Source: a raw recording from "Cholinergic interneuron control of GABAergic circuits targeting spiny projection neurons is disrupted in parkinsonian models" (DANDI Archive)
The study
The authors ask how cholinergic interneurons act on GABAergic circuits targeting spiny projection neurons in mouse striatum, and compare healthy with parkinsonian-model mice. One part images electrically evoked acetylcholine release in 280 µm sagittal brain slices.

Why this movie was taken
It is one of many repeated trials across fields, slices and animals, collected to compare groups; it was not chosen for what it shows. Control mouse 3 (male C57BL/6), slice 2, field 2, trial 2. Two-photon imaging (920 nm) of GRAB-ACh3.0, a membrane sensor that brightens on binding extracellular acetylcholine. Left: fluorescence, fixed contrast. Right: dF/F against the 3 s before the pulse, black -20%, white +150%. The field is a disc 50 µm across; corners and central dot are unscanned. 182 frames, 0 to 9.299 s, about 0.05 s apart. One electrical pulse is logged at 4.95 s, from a bipolar electrode outside the field. Frames are smoothed over 3 frames and in space, so onset timing is slightly blurred; fine flicker is photon noise. Motion and bleaching are uncorrected. No cells are labelled; drug treatment for this trial is not given here.

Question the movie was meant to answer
Does sensor fluorescence change around a single electrical pulse in control striatum and, if so, when, where and for how long?

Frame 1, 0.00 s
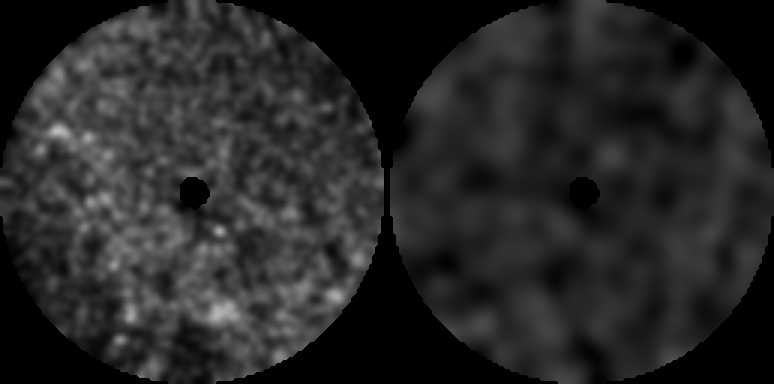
The striatal neuropil is at rest here, nearly 5 s before the pulse, with no organised acetylcholine release visible. Cholinergic interneurons make up only a few percent of striatal neurons, but their axons branch so densely that a 50 µm field should contain many release sites, even with no interneuron cell body in it. In other slice work these cells fire spontaneously at a few hertz, acetylcholinesterase clears what they release quickly, and muscarinic autoreceptors restrain further release. The transmitter acts on muscarinic receptors of spiny projection neurons and on nicotinic receptors of GABAergic interneurons and dopamine axons.

GRAB-ACh3.0, built on a muscarinic receptor, reports acetylcholine reaching the membranes that carry it. Its resting fluorescence is grainy and uneven, with a few brighter spots and darker patches; these probably reflect sensor density and fine processes, with somata or fibre bundles excluding signal, rather than local transmitter levels. The dF/F map stays near zero, and its faint mottling fits photon noise. Some tonic acetylcholine may be present, but dF/F subtracts any steady level.

The pulse will test whether axons driven synchronously, directly or through other excited fibres, release enough acetylcholine to outpace clearance, and how long it persists.

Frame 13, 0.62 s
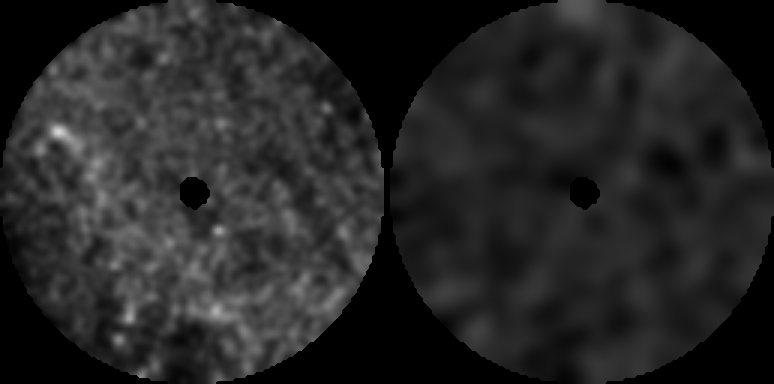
The striatal neuropil stays at rest through these 0.6 s, with no release event that the sensor can resolve. The faint lighter and darker patches in dF/F change place from frame to frame and none grows, spreads or decays in one spot, as a puff of acetylcholine binding GRAB-ACh3.0 would be expected to do.

The brighter spots and short streak in the resting fluorescence do hold their positions, as does the dark patch at the field's edge. That supports the earlier reading that they are fixed structure, probably sensor-rich membrane and a region with little labelled membrane, and it shows that the tissue is not drifting noticeably.

This quiet does not mean the cholinergic axons are silent. Interneurons firing a few times per second could have released transmitter within this window, but scattered, unsynchronised release that acetylcholinesterase clears quickly may stay below the noise.

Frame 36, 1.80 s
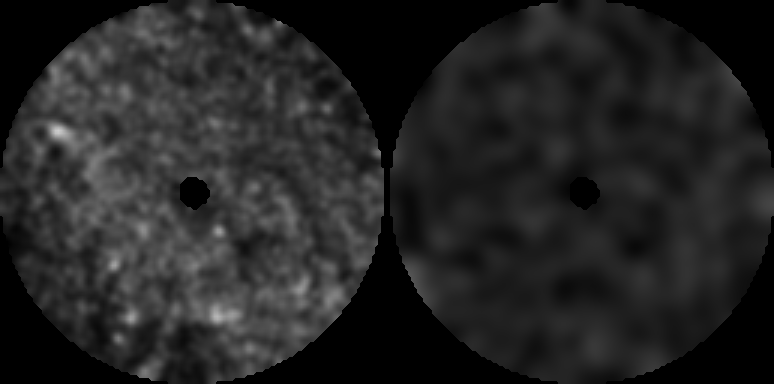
The striatal neuropil remains at rest, and GRAB-ACh3.0 shows no acetylcholine transient across this further 1.2 s. One faint patch near the field's centre lingers from about 1.4 to 1.6 s and is gone by 1.8 s, but it is no stronger than the flicker elsewhere, so it cannot be counted as release.

These frames also say something about slow changes. Almost all of them precede the 3 s baseline used for dF/F, which begins at about 1.95 s, and the field mean eases from about 3% above that baseline to about 2%. A slow, field-wide fade of this size is probably light bleaching of the sensor, although a small fall in acetylcholine tone would look the same. Nothing larger is under way, so tone is not shifting greatly. If the interneurons are firing spontaneously, release and breakdown by acetylcholinesterase are probably close to balance, but a silent network would look the same.

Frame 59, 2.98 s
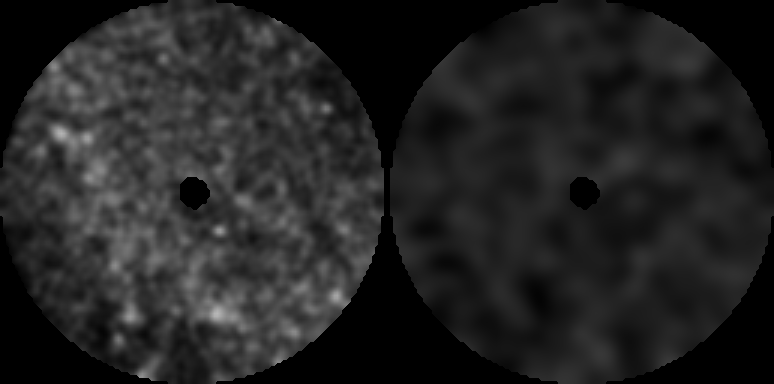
The striatal neuropil is still at rest, with no acetylcholine transient standing out from the noise over this further 1.2 s. A faint brightening beside the unscanned centre at 2.00 s is gone by 2.21 s and is no more than ordinary flicker, while the bright spots and dark patch in resting fluorescence keep their places.

From about 1.95 s these frames belong to the dF/F baseline itself, so a mean near zero is partly built in and says less about tone than the earlier frames did. What remains informative is the absence of any field-wide rise and fall. In living animals, striatal acetylcholine fluctuates as shared inputs coordinate the interneurons. A slice cuts many of those inputs, so any pacemaking interneurons here are probably firing out of step, and their small, scattered releases would not add up to a signal this sensor could show.

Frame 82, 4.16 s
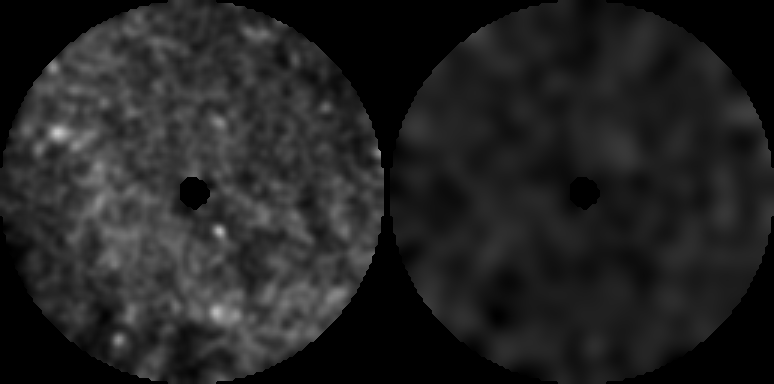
The striatal neuropil is still at rest 0.8 s before the pulse, with no acetylcholine transient above the noise. A faint patch near the field's edge at 3.19 s has faded by 3.39 s, and one beside the unscanned centre at 4.16 s is no brighter than ordinary flicker. The bright spots in GRAB-ACh3.0 fluorescence hold their places, so the same membrane is still in view.

This long quiet matters for the coming test. In other slice work, striatal acetylcholine release depresses strongly after a single stimulus, partly through muscarinic autoreceptors, and takes time to recover. With no synchronised release seen since the recording began, the terminals have probably not been depressed by any recent shared discharge, although unseen spontaneous firing could still keep some of them partly depressed.

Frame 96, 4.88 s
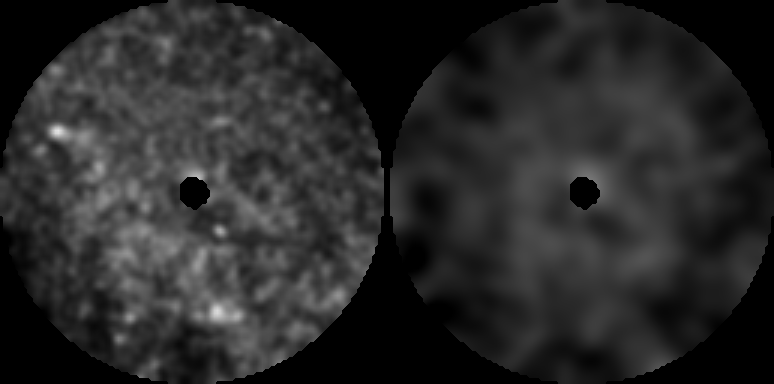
The striatal neuropil begins its response to the pulse here: GRAB-ACh3.0 reports a diffuse rise in acetylcholine across the inner field at 4.88 s, after a flat map through 4.83 s. Unlike the earlier flicker, this rise joins up over tens of micrometres. That fits many cholinergic axon sites releasing almost together, with transmitter spreading between them, better than a puff from one terminal.

The label precedes the logged pulse by 0.07 s, but three-frame smoothing pulls the first post-pulse signal into this frame, so it is not evidence of release before stimulation. A spontaneous event is unlikely, because fields from other control slices begin to rise at this same point relative to the pulse.

The outer rim stays near baseline. The same centre-first pattern appears in those other fields, so it almost certainly reflects the order of scanning, with the rim sampled before the pulse and the inner part after it, and does not show that release starts centrally. Resting bright spots hold their places, arguing against tissue movement.

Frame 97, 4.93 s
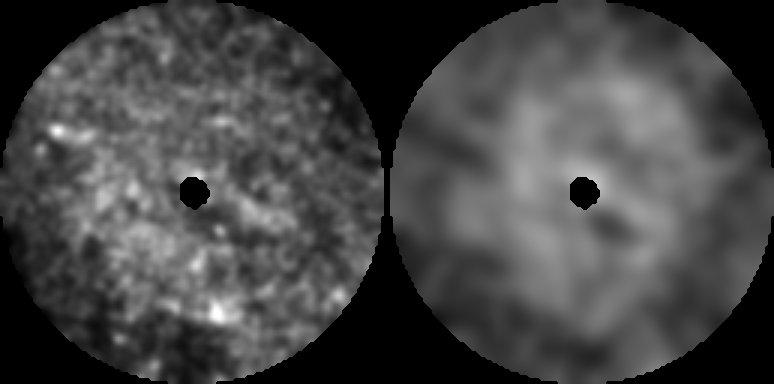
The cholinergic axons have now released acetylcholine across most of the field. Within one frame, GRAB-ACh3.0 climbs from roughly 15-20% to about 55-70% above baseline in the inner field, and raw fluorescence brightens too. This growth confirms that the diffuse rise at 4.88 s was the start of a real transient. The label still precedes the logged pulse slightly, but smoothing mixes in later signal, so an evoked response remains the best reading.

No single hotspot seeds the rise; patches many micrometres apart brighten together, as expected if dense axons fire nearly synchronously and release outruns acetylcholinesterase. The rim is rising but lags, which still fits scan order better than a spreading wave.

One patch beside the unscanned centre, roughly 5 by 7 µm, stays low. A bright resting spot lies inside it, and this spot may be autofluorescent material or sensor inside a cell, beyond the reach of extracellular acetylcholine. The weak patch is much larger than the spot, so a structure with little responsive surface membrane, such as part of a cell body or a thick process, probably fills the rest.

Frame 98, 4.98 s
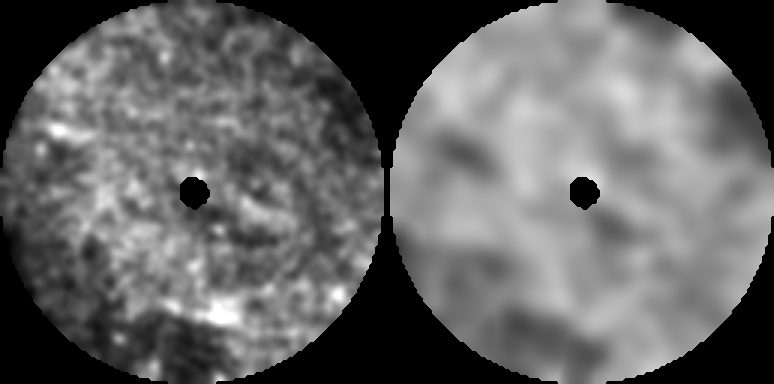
Acetylcholine now bathes nearly the whole field. GRAB-ACh3.0 stands roughly 80-100% above baseline in the inner field and 60-90% in much of the outer field. The rim has gained most since 4.93 s and is catching up, which fits near-simultaneous release seen through scan order and temporal smoothing; other control fields show the same lag, so a spreading wave is unlikely. Nothing is falling yet. Part of the continuing climb is probably sensor binding kinetics and smoothing rather than continued release.

The response is patchy. One weak area overlaps the dark territory at the field's edge, where a soma or fibre bundle probably leaves little sensor-bearing membrane. Another is a strip about 8 µm long and 3-4 µm wide alongside and partly over the resting bright streak. Resting fluorescence in this strip is no lower than around it, so it is not an empty gap. It probably holds fluorescence that cannot respond, such as sensor inside a process or autofluorescent material. In either case a weak signal need not mean less acetylcholine.

The bright spot bordering the large dark patch does brighten strongly, so it probably includes responsive surface sensor. The patch beside the unscanned centre still responds weakly.

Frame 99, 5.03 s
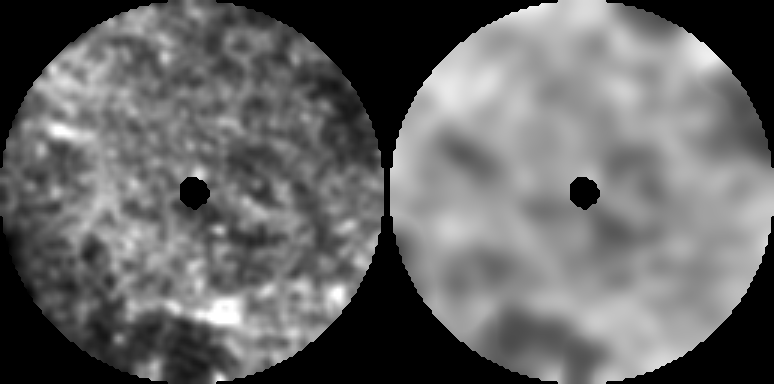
The acetylcholine transient is at or near its peak, with clearance probably beginning to match and overtake release. GRAB-ACh3.0 averages about 83% above baseline over the field. It has slipped across much of the inner field, from about 80-100% to 70-90%, while parts of the rim still climb to roughly 110-130%. The inner field rose first and now softens first, which fits one brief, nearly synchronous release sampled in scan order, although regional differences in release or clearance could contribute. One frame of decline is modest against the noise.

Acetylcholinesterase probably helps end the transient. In a model of striatal acetylcholine, concentration falls very fast close to release sites but over hundreds of milliseconds a few micrometres away (PMC8878708), so a field-wide signal like this one may blend both, with sensor unbinding added.

The weak areas at the field's edge, beside the resting streak and beside the unscanned centre persist, supporting fixed structure with little responsive sensor.

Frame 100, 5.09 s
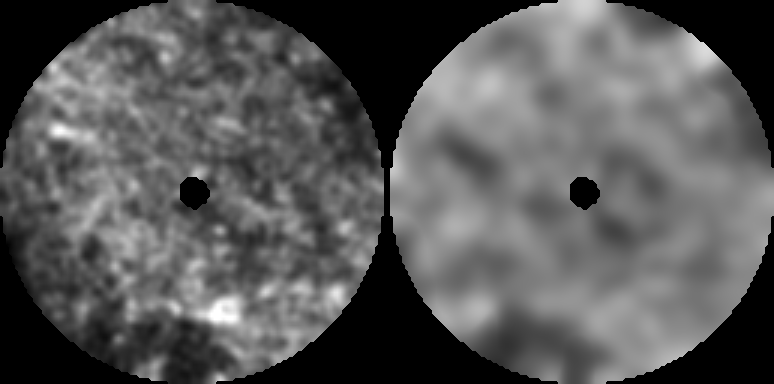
Acetylcholine clearance now outpaces release across the whole field. The fall seen at 5.03 s in the inner field has continued, with GRAB-ACh3.0 down to roughly 60-75% above baseline there, and the rim has turned over too, its strongest stretch dropping from about 130% to 95-100%. A second, field-wide drop takes the decline beyond noise and places the peak around 4.98-5.03 s. Release was therefore probably one brief volley, with little sign of prolonged or repeated firing.

The signal sinks in place, without a bright front moving across the tissue. That fits acetylcholinesterase breaking transmitter down locally throughout the neuropil better than a plume drifting away. The rim remains brighter than the centre, as its later sampling would predict.

The fall over one frame is steep, so sensor unbinding may slow it less than I suggested, although one smoothed step cannot give a decay rate. The weak strip and edge territory persist, again consistent with fixed structure.

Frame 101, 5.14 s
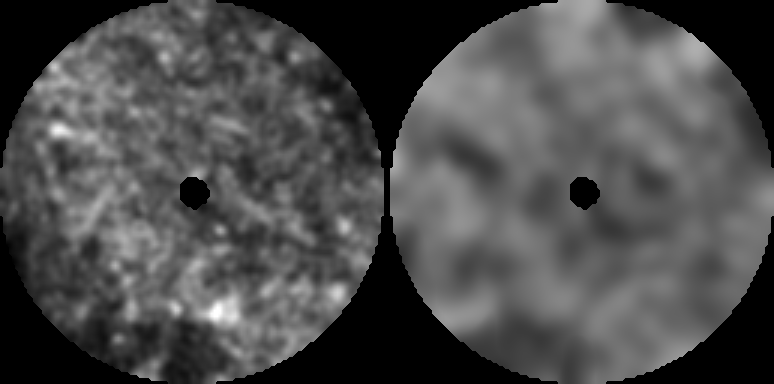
The neuropil keeps clearing acetylcholine faster than it is released, about 0.2 s after the pulse. GRAB-ACh3.0 has fallen by another 15 percentage points or so, to roughly 40-55% above baseline across the inner field and about 60-80% along the brighter parts of the rim. The inner signal is therefore near half its peak only about 0.15 s after peaking, although smoothing and sensor unbinding make this an imperfect measure of how long free transmitter lasts.

No patch rebrightens, so there is no sign of a second volley. Muscarinic autoreceptors may be restraining further release, but one pulse with rapid breakdown by acetylcholinesterase would look the same.

The strip beside the resting streak and the patches near the unscanned centre were weak at the peak and remain weakest now. That persistence favours fixed differences in responsive sensor over unusually fast local clearance. In other work, a brief transient like this activates nicotinic receptors quickly, while muscarinic signalling outlasts it.

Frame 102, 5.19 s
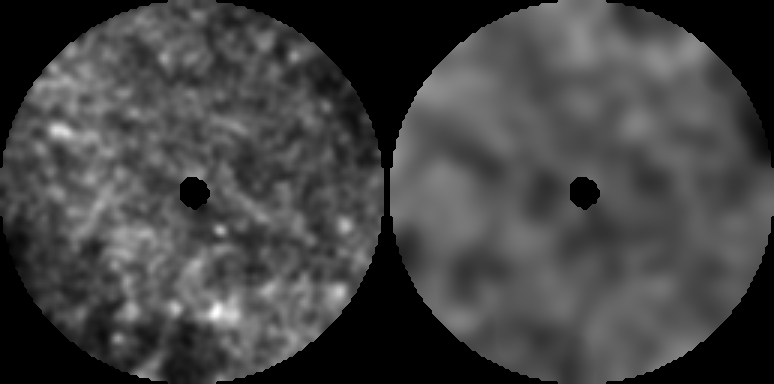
The neuropil is still clearing acetylcholine faster than it releases it, but the fall is getting smaller. GRAB-ACh3.0 drops by roughly another 10 percentage points, to about 30-45% above baseline across most of the inner field and 50-65% in the brighter parts of the rim. The steps shrink as the signal shrinks, as expected if acetylcholinesterase removes transmitter, or the sensor releases it, in proportion to what remains. These few smoothed frames cannot say which sets the pace.

The weak strip beside the resting streak barely changes while its neighbours sink toward it, so it stands out less. That again suggests little responsive sensor there; unusually fast clearance would have lowered it further. One patch of inner neuropil stays a little brighter than its surroundings, but it was already brighter at 5.14 s and does not grow, so it is not evidence of renewed release. Acetylcholine signal clearly outlasts the pulse by more than 0.2 s.

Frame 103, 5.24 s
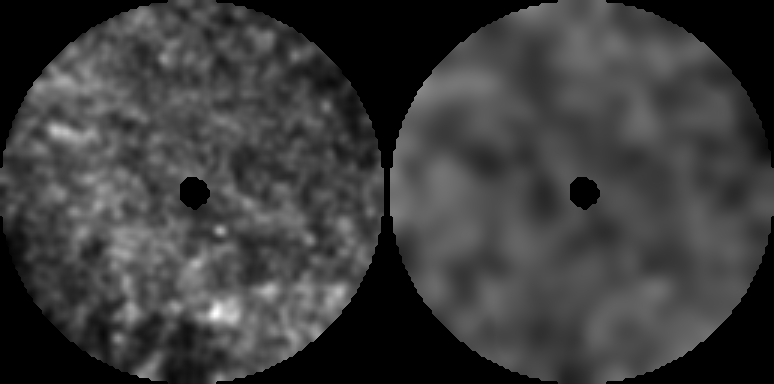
The neuropil keeps clearing acetylcholine about 0.3 s after the pulse, and the tail is getting shallow. GRAB-ACh3.0 has lost roughly another 5-10 percentage points, leaving about 20-35% above baseline across most of the inner field and 35-50% along the brighter rim. Each recent frame has kept nearly four-fifths of the signal before it, which gives a decay constant of about 0.2 s. That is a property of the sensor signal; free acetylcholine could be gone sooner if unbinding is the slow step.

The brighter inner patch noted at 5.19 s dims along with its surroundings, so it still gives no sign of renewed release. The weak strip beside the resting streak and the patch beside the unscanned centre remain low, in keeping with little responsive sensor there. Other contrasts are now close to the flicker and should not be read as local differences in clearance. The field has not yet returned to rest.

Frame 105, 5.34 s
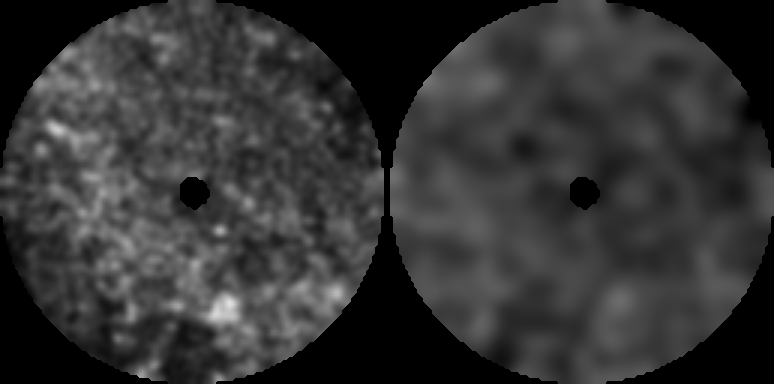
The neuropil is in the shallow tail of its acetylcholine response, still losing signal about 0.4 s after the pulse. GRAB-ACh3.0 falls over these 0.1 s to roughly 10-20% above baseline across much of the inner field and 20-30% in the brighter outer parts. That loss roughly follows the decay estimated at 5.24 s, so the field as a whole shows no clear second, slower phase of clearance and no renewed release.

One place departs from this. Beside the bright resting spot that borders the dark territory, the signal holds at about 40% while the field mean drops from 31% to 21%, so acetylcholine may be leaving this site more slowly, although neighbouring frames share data.

One half of the field sits a few percentage points lower than the other. A spot at the edge dips below baseline where resting fluorescence is dim; few photons make dF/F unreliable there, so it need not mean acetylcholine fell below its resting level. The weak strip beside the resting streak no longer stands out reliably, as expected when its responsive neighbours approach rest.

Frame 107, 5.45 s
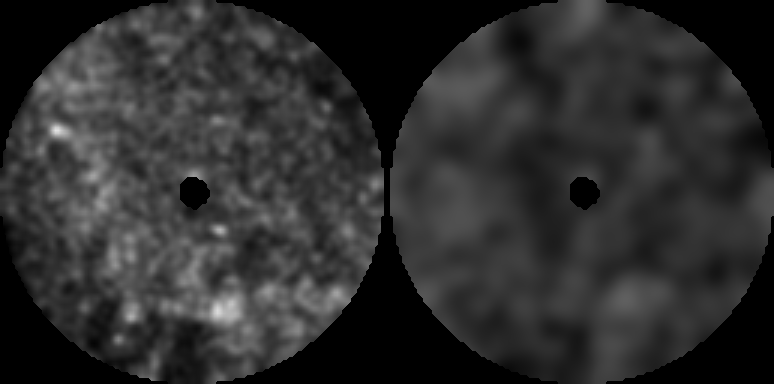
Most of the neuropil has nearly finished clearing the evoked acetylcholine, about 0.5 s after the pulse. GRAB-ACh3.0 falls to a field mean of about 13% above baseline, roughly 5-15% across much of the inner field and 15-25% in the brighter outer parts. This is close to the decay estimated earlier, so most of the field still needs no second, slower phase of clearance.

Two places lag behind. The patch near the bright resting spot that borders the dark territory, and a stretch near the rim on the far side of the resting streak, both remain near 35%. Denser sensor alone does not explain this: at the peak these sites were only about 1.2 to 1.5 times the field mean, and now they are more than 2.5 times it. Acetylcholine probably lingers there, through slower clearance or heavier local release, although a small shift in focus around a bright structure could contribute. Neither site is growing or spreading, which argues against renewed release.

The difference between the two halves has shrunk to about 2 percentage points and is not secure. Several small areas now reach baseline or just below, within the flicker, so they do not show a pause in tonic release.

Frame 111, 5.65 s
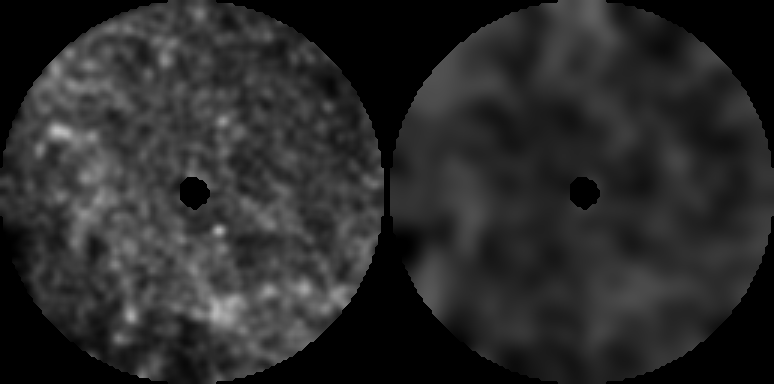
The neuropil has cleared most of the evoked acetylcholine by 0.7 s after the pulse and is close to rest. GRAB-ACh3.0 averages about 9% above baseline, roughly 0-15% across most of the inner field, with a few stretches near 20-30%. The decline has become too shallow to follow frame by frame. The earlier decay would leave only about 4-5% here, so a small slower tail is probable, from residual transmitter or slow sensor unbinding. The slow fade seen before the pulse runs downward, so it cannot create this excess.

The patch near the bright resting spot and the stretch near the rim beyond the streak have dimmed, but only to about 25%, so both still stand well above their surroundings and are still losing acetylcholine more slowly than the rest. The difference between the two halves of the field has vanished, so it did not mark a regional difference in clearance. A thin brighter strip changes shape and does not grow, so it gives no good evidence of renewed release. The dip at the dim edge is again unreliable.

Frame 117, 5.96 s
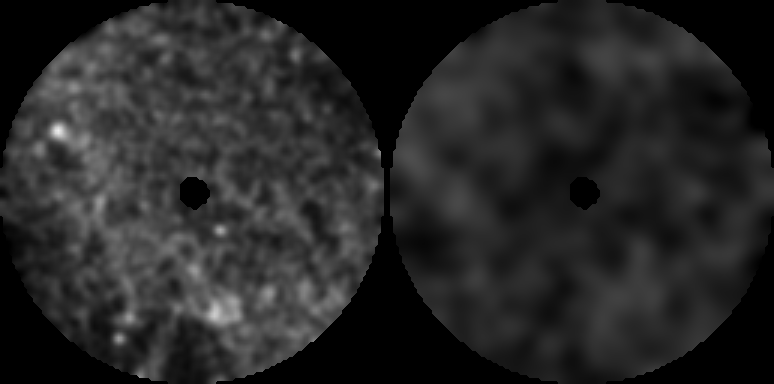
The neuropil has almost returned to rest about 1 s after the pulse, with no second acetylcholine transient. GRAB-ACh3.0 reads roughly 0-10% above baseline over most of the field, and the mean has halved since 5.65 s, from about 9% to 4-5%. The fast decay is over, and what remains is a small slow component, from residual transmitter, slow sensor unbinding or modest renewed spontaneous release.

This slow component is uneven. The patch near the bright resting spot beside the dark territory and the stretch near the rim beyond the resting streak both still hold near 20%, four to five times the field mean. They have outstood the field for well over half a second, far longer than the resting flicker ever stays in one place, and they are fading without growth or spread. Locally slow clearance or lingering transmitter is the likeliest reading, although a slight focal shift around these bright structures cannot be ruled out.

The resting streak now looks more like a compact spot, which noise in a single frame could explain.

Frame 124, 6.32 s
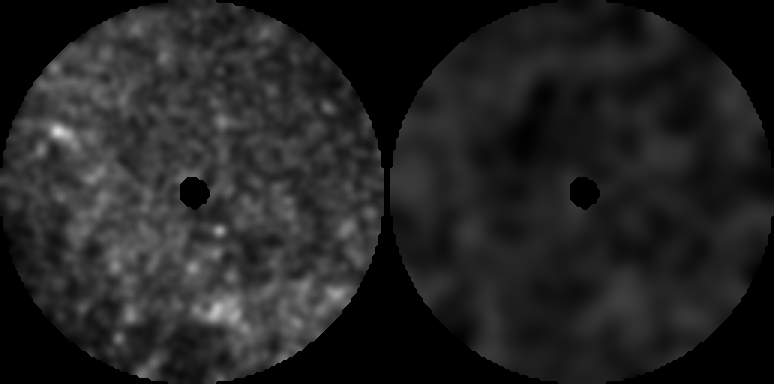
Most of the neuropil is now back at its resting acetylcholine level, about 1.4 s after the pulse. GRAB-ACh3.0 has slipped from a field mean of 4-5% to about zero, so the slight excess at 5.96 s has gone. A small slow tail, from residual transmitter or sensor unbinding, probably explains that excess, since the pre-pulse fade of about 1% per second is too slow to remove it in this time.

The patch near the bright spot bordering the dark territory is the exception. It still reads about 15-20% above baseline, without growth or spread, so this one site is recovering far more slowly than its surroundings. The stretch near the rim beyond the streak, which had also lagged, has dropped close to rest.

A faint patch between the centre and the rim strengthens to about 20% by 6.06 s, then breaks up and weakens, which is too brief and weak to count as spontaneous release. With no second volley, any resumed interneuron firing is too weak or unsynchronised to resolve here.

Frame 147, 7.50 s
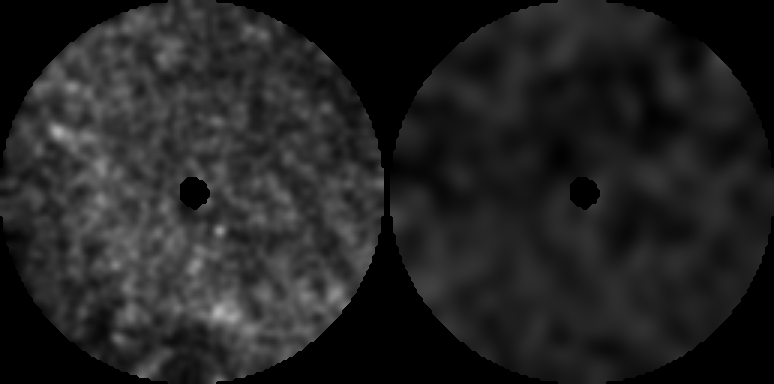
The neuropil has settled back at its resting acetylcholine level, and nothing organised happens between about 1.4 and 2.5 s after the pulse. GRAB-ACh3.0 stays close to baseline across the field, with faint light and dark patches that change place as they did before stimulation.

The patch near the bright spot bordering the dark territory is the last to recover. It still reaches about 25% at 6.6 s, drops to about 10% by 6.8 s and stays slightly above its surroundings to the end of this interval. Slow local clearance is possible. A sideways drift is too small to explain it, but a change of focus around that bright structure remains possible.

The field does not dip clearly below its pre-pulse level. In other work, cholinergic interneurons can pause firing after synchronous activation, but a pause here could go unseen if tonic acetylcholine contributes little to sensor fluorescence. The mean is about 1% below baseline, in line with the slow fade seen before the pulse, so a little bleaching is likely. Whether the terminals have recovered their capacity to release cannot be judged without a second pulse.

